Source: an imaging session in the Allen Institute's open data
# Same picture, different cells: eye movements and arousal in the deep visual cortex of a mouse that barely did its task

This mouse was supposed to lick whenever a flashing picture changed. It caught 19 of 270 changes, little more than its stray licks would have earned by luck. For most of the hour it fidgeted, ran, or sat with a shrinking pupil, and at one point it went 15 minutes without a lick. Its visual cortex registered the pictures and their changes throughout.

The session therefore shows what deep excitatory neurons do with a picture that their owner makes little use of, and much depended on the animal. A flick of the eye of about five degrees handed an unchanged picture to a partly different set of cells. For one flash, it also produced at least half the extra activity of a real change. Arousal made the cells' responses larger and kept them growing for longer. The picture was represented best during running, when the mouse hardly ever answered.

## The circuit and the experiment

The cells lie 375 micrometres deep in primary visual cortex, probably near the top of layer 5. From other work, excitatory neurons at this depth combine input from the thalamus and the upper layers, and send the result to other cortical areas and to subcortical targets. Their receptive fields, the patches of the scene they respond to, move with the eye. They also receive signals about movement and arousal.

Two-photon imaging followed 182 neurons carrying the calcium indicator GCaMP6f, 31 times a second, in a head-fixed, four-month-old male on a running disc. One of eight natural pictures appeared for 250 ms, followed by 500 ms of grey, and repeated until another replaced it. A prompt lick after a change earned water, and a premature lick postponed the change. About one flash in 25 was left out. The mouse had been trained on different pictures, and this was only its second session with these. Five minutes of grey screen came before and after the task, and a short film ended the session.

A response here is the percentage rise in a cell's fluorescence 100 to 350 ms after a flash begins. Averages over all cells are small, 1 to 2%, because most cells are quiet on any one flash. A good part of such a population average comes from the neuropil, the mesh of axons and dendrites around the cell bodies. Measurements come from this one session; other work and guesses are marked as such.

## 1. A few cells carry each picture

Over the first few flashes after a change, three quarters of the cells (137) brightened to at least one picture. That figure is generous, because the neuropil brightened too. Only 70 cells (38%) responded more than their own surroundings. Fifty-three responded strongly, by more than 5%, and 39 of these did so for a single picture. Each picture had just 6 to 13 strong responders, and about a fifth of them dropped out when long runs of repeats were included. The others were not all blind: 16 of the 45 cells that ignored every picture followed the film reliably.

Strong responders reached half their peak at a median of 121 ms, with the central 80% between 93 and 159 ms. Their order was stable, correlating at 0.89 between separate halves of the trials, although calcium handling as well as firing time could set it.

A linear readout, tested on flashes it had not learned from, named the picture on 89% of single flashes, where chance is 12.5%. Ten random cells gave 34%, 40 gave 60% and 80 gave 76%. Eight cells, the best one for each picture, gave 71%. After a change, the whole population identified the new picture 68% of the time by about 110 ms and 86% by about 180 ms. Subtracting the neuropil signal in full left overall accuracy at 88%.

Such sparseness probably arises because a cell fires strongly only when a picture puts the right feature inside its receptive field. If so, moving the eye should change which cells fire.

## 2. A few degrees of gaze change which cells respond

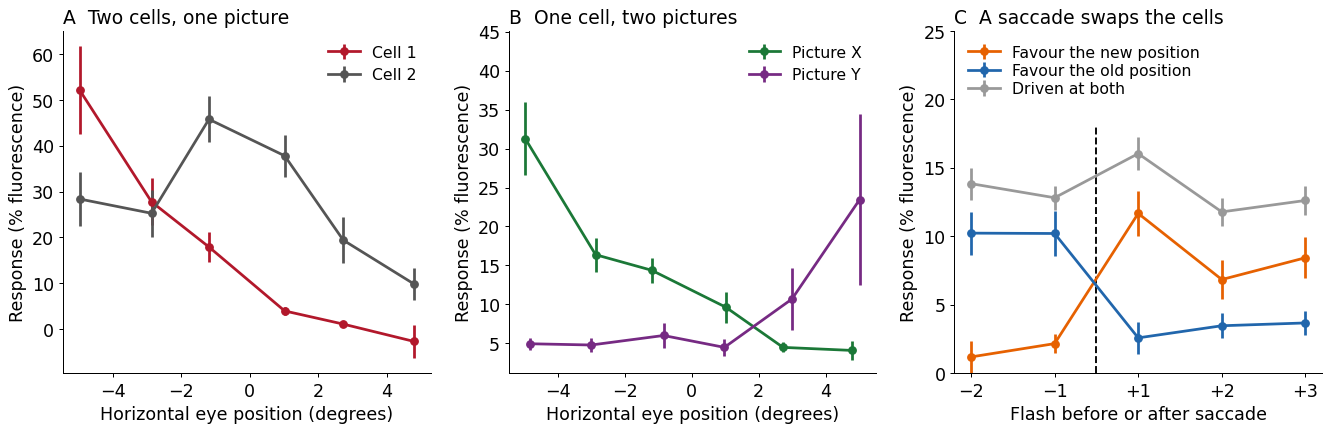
The eye stayed within a horizontal range of roughly ten degrees for 90% of the task, and made a saccade, a rapid jump, about three times a minute. That small range mattered. One example cell answered its picture with a 52% rise at one end of the range and was silent at the other (panel A). Of the 71 strong pairings of a cell with a picture, 35 depended on eye position beyond what arousal, repetition, elapsed time and brain motion could explain. Among pairings with no positive response, 10% passed the same test, so the count may be a little high. In 21 strong pairings the response differed more than twofold between eye positions only 5.5 degrees apart.

Gaze acted powerfully on a minority of cells, but on average arousal mattered at least as much. Horizontal eye position alone accounted for about 6% of the flash-to-flash variance of a strong response, running and pupil size together for about 9%, and recent repetition for 2.5%. The pupil also shifted about three degrees vertically between the lowest and highest arousal, so some of arousal's share may belong to gaze. About four fifths of the variance remained unexplained.

Cells could carry a signal about eye position itself, or they could simply be seeing a different piece of the picture. The evidence favours the second. A cell's preferred direction of gaze held across separate showings of the same picture (correlation 0.72) but hardly carried over to other pictures (0.07). Some cells reversed their preference between pictures (panel B).

Saccades made during the grey gap show the handover directly (panel C). Cells known from other trials to favour the new eye position jumped from a 2.2% response to 11.7% on the very next flash. Cells favouring the old position fell from 10.2% to 2.6%. Slow drift of the tissue could not produce such opposite, lasting steps.

The code bent without breaking. A readout that learned the pictures with the eye to one side scored 88% on that side and 77% on the other. Part of what looks like noise in these neurons is probably an accurate report of a shifted retinal image.

## 3. A saccade briefly imitates a change of picture

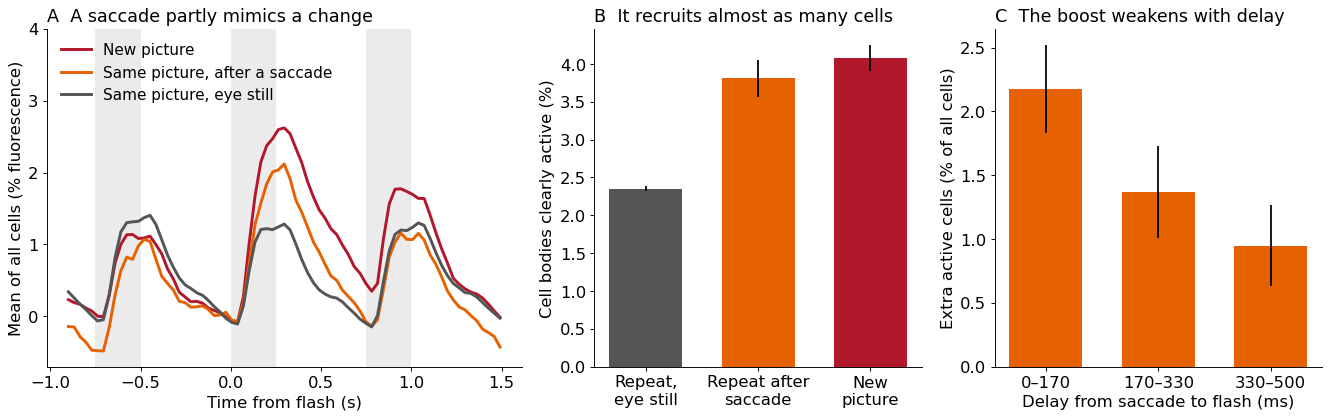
On 93 occasions the eye jumped, by a median of 5.5 degrees, during the grey gap between two repeats of a picture. The next flash drew a population response of 1.73%. Repeats matched for picture and arousal drew 1.16%, and real changes 2.39% (panel A). The saccade thus supplied nearly half of the extra response to a change. In the cell bodies the imitation was closer. The share of cells rising clearly above their noise, with the neuropil discounted, went from 2.4% to 3.8%, against 4.1% for a change (panel B). One flash later most of the boost was gone.

Body movement does not explain it. Wheel movements that began without a saccade gave no comparable boost, and the effect was intact when the mouse was not licking and when the brain barely moved.

The obvious explanation is that the shifted picture lands on fresh, unadapted synapses. Some results fit. The extra response was at least three times larger in cells tuned to the picture on the screen than in other visual cells, and newly recruited cells overshot on their first flash. Two results suggest that this is not the whole story. The boost did not grow reliably with the size of the saccade. It also weakened with time, although fresh synapses should stay fresh until they are used. A flash arriving within 170 ms of the saccade recruited an extra 2.2% of the cells, and one arriving 330 to 500 ms after it an extra 1.0% (panel C).

The population also responded to saccades on a plain grey screen, by 0.9% across 30 saccades. Adding that response to an ordinary flash response predicts only about a quarter of the boost overall, but most of it at the shortest delays, and the remainder showed no trend with delay. In other work, mouse visual cortex receives a non-visual saccade signal from the pulvinar nucleus of the thalamus (Miura and Scanziani, 2022), and excitatory cells in deep layers respond to saccades more often than superficial ones (King and colleagues, 2023). My guess is that such an input, lasting a few hundred milliseconds, adds to the drive from fresh synapses. The screen's edges also move across the retina, so a purely visual account remains possible.

This creates a problem for any area that looks for changes in these cells' output. A readout set to raise false alarms on 5% of ordinary repeats flagged 48% of real changes, but also about 28% of repeats that followed a saccade. Whether the mouse was fooled is unclear. It licked after 11% of those flashes and 6% of ordinary ones, a difference within chance.

## 4. The cells remember a picture for seconds, and faintly for a minute

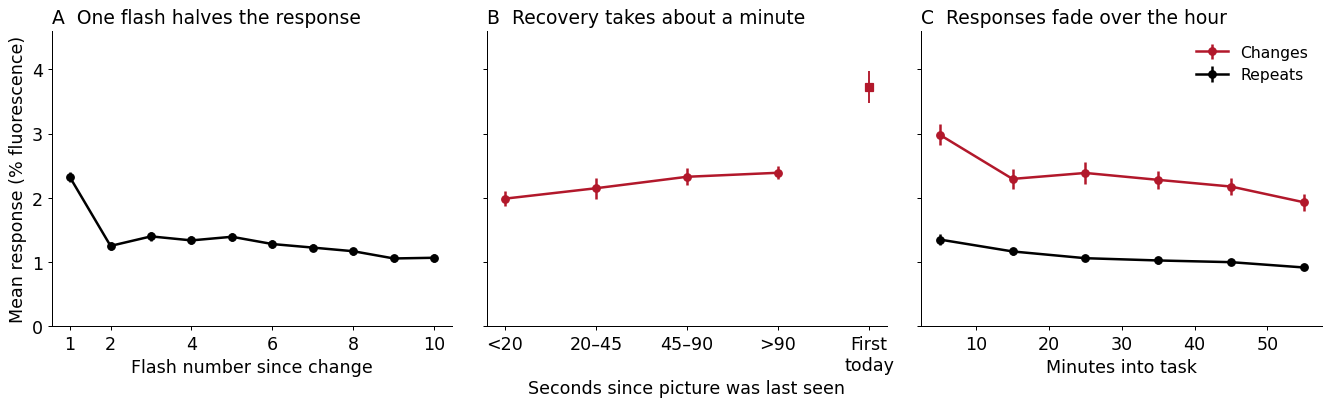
As is usual in this task, a new picture drew about twice the population response of a well-repeated one, 2.3% against 1.1%. Most of the fall came between the first and second flash (panel A). The strong responders were steadier, with a ratio of only 1.4. A change also widened the clearly active group, from about 2% of cells to 4%.

A weaker trace outlasted the intervening pictures. With picture and arousal accounted for, a picture returning within 20 seconds drew 2.0%, and one absent for more than 90 seconds drew 2.4% (panel B). The seven changes that introduced a picture for the first time that day drew 3.7%, although all fell in the first four minutes and five came with free water. At matched arousal, responses to both changes and repeats ended the hour about a third smaller than they began (panel C).

In other work, a network model with short-term depression of synapses resembled both the neural responses and the errors of mice in this task (Hu and colleagues, 2021). Such depression is a likely source of the fast drop. The minute-long trace is specific to the picture and suggests a slower form of adaptation. The hour-long decline could be these nearly new pictures becoming familiar, but one session cannot separate that from general habituation or from drift of the tissue, which crept about 16 micrometres sideways.

## 5. Arousal strengthens the response and keeps it going

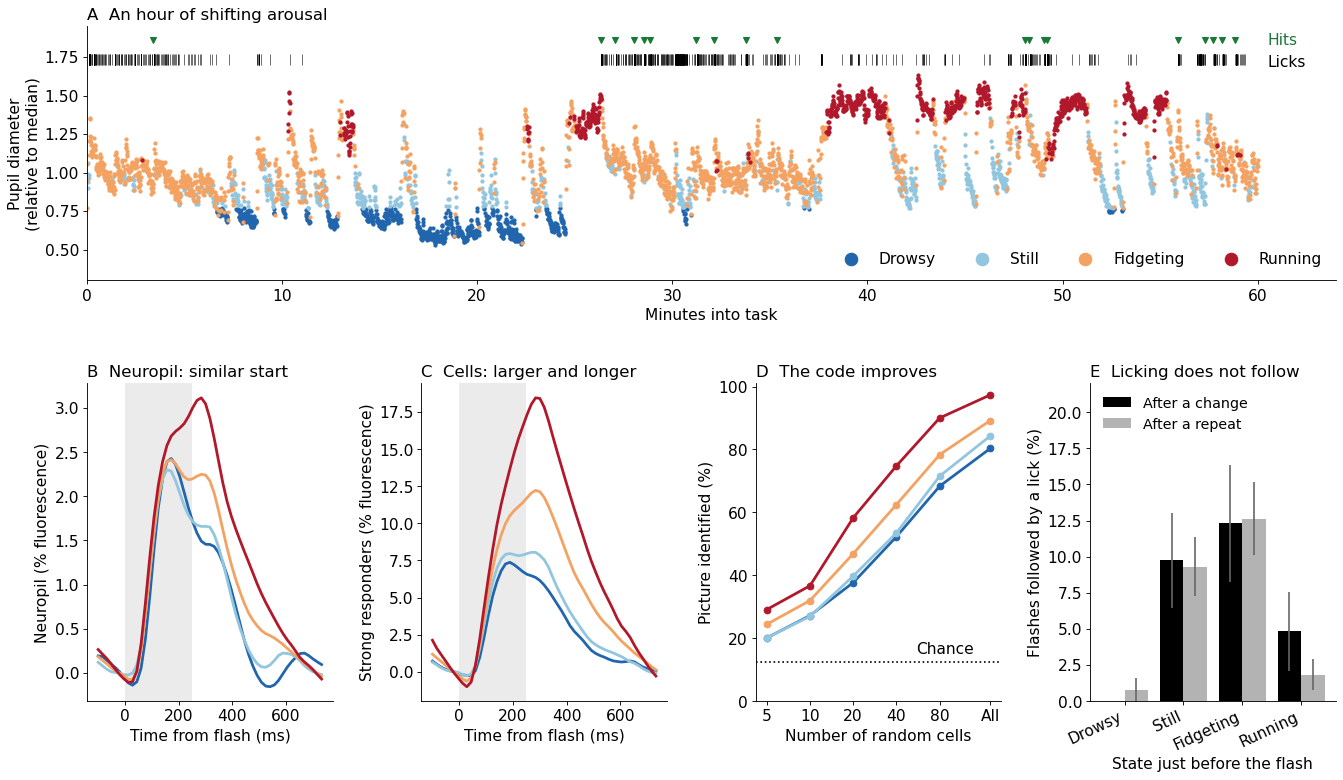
The mouse passed through four states (panel A). It ran for about 19% of the task, fidgeted on the disc for 44%, and sat still for 20%. For the remaining 17% it was motionless with a pupil about half its running diameter, which I call drowsy, although sleep was not measured.

The neuropil's first reaction to a flash was similar in all four (panel B). At 100 to 160 ms, its running response was only 1.1 times the drowsy one. At 225 to 350 ms it was about twice as large. The population average followed the same course.

The strong responders felt arousal from the start (panel C). Running raised their response 1.6-fold in the early window and 2.7-fold in the late one, and subtracting the neuropil in full left both gains intact. In the drowsy cortex their fluorescence began to fall while the picture was still on the screen, whereas in the running cortex it climbed until the picture went off. The share of cells clearly active on a repeat doubled, from 1.4% to 3.0%. Most running came late in the session, yet the same contrast separated running from stillness within the last 23 minutes.

The larger, longer response came with a better code (panel D). The picture could be read on 80% of drowsy flashes, 85% of still ones, 90% during fidgeting and 98% during running. Twenty cells in the running mouse did better than 40 in the drowsy one. A wider pupil admits more light, so some of this gain may begin in the eye.

Arousal did not alter the relative size of the change signal. Changes drew 2.0 to 2.1 times the population response to repeats in every state. Adaptation and arousal behaved like two separate multipliers on the same input.

Electrical recordings have shown that locomotion shifts mouse visual cortical neurons from transient to sustained responses (Horrocks and colleagues, 2024), and this deep population agrees. A plausible mechanism, untested here, is that arousal makes the cells more responsive to a similar first volley of input, and also weakens a brake, such as delayed inhibition, that cuts the response short in quiet states.

## 6. The cortex saw the changes that the mouse missed

Licks followed 7.4% of changes and 6.4% of the repeats at which a change could have come. Licking was nearly absent in drowsiness, rare during running and commonest in the middle states. In none of these states, judged just before the flash, did a change draw reliably more licks than a repeat (panel E above).

The cells gave no sign of failing. Their response averaged 2.3% on the 19 hits and 2.3% on the 251 misses, and they identified the new picture on 91% of the misses. With so few hits, many probably lucky, a modest difference could be hidden. Still, a lack of picture information in this patch of cortex cannot explain the behaviour. Nor was the mouse simply idle, for it licked prematurely on 291 of 604 trials. My guess is that the failure lay in unsteady motivation, or in circuits that turn the signal into action.

Something did happen just before the mouse acted. In the 300 ms before 263 unrewarded licks, fluorescence rose by 0.8% beyond what the flashes predicted, and 111 cells took part. This looks like preparation, but the brain shifted by about three micrometres at the same moment. When the mouse was not running, the rise grew from 0.3% with the smallest shifts to 1.2% with the largest. Wheel movements without licks produced an equal rise in much the same cells. Only one or two cells showed a clear increase in distinct calcium events. The signal is best read as a by-product of the body moving, whether neural or optical, and gives no evidence of a decision forming here.

## 7. A missing picture stirs only three cells

When a flash was omitted, as happened 187 times, the population's event activity stayed at its between-flash level. Just three cells rose clearly during the long gap, each producing an event on 14 to 27% of omissions. All three were on average less active during the task than on a steady grey screen, so they may be cells that flashes suppress and a pause releases. Their activity in the gap was about twice their grey-screen level, which could reflect a rebound or a weak expectation signal.

The flash after an omission drew a response 37% larger than the flash before it. An extra three quarters of a second of recovery from adaptation is the simplest explanation.

## What this circuit appears to do

In this mouse, deep excitatory cells reported what was on the retina and how recently it had been there, even though the animal made little use of the report. Picture and gaze together chose the cells. Recent history and arousal both set how many joined in and how strongly, and arousal also prolonged their response. A burst from this population could mean a new picture, a picture returning after a pause, or a movement of the eye. Telling these apart would probably require a downstream area to attend to which cells fired, and to know what the eye had just done.

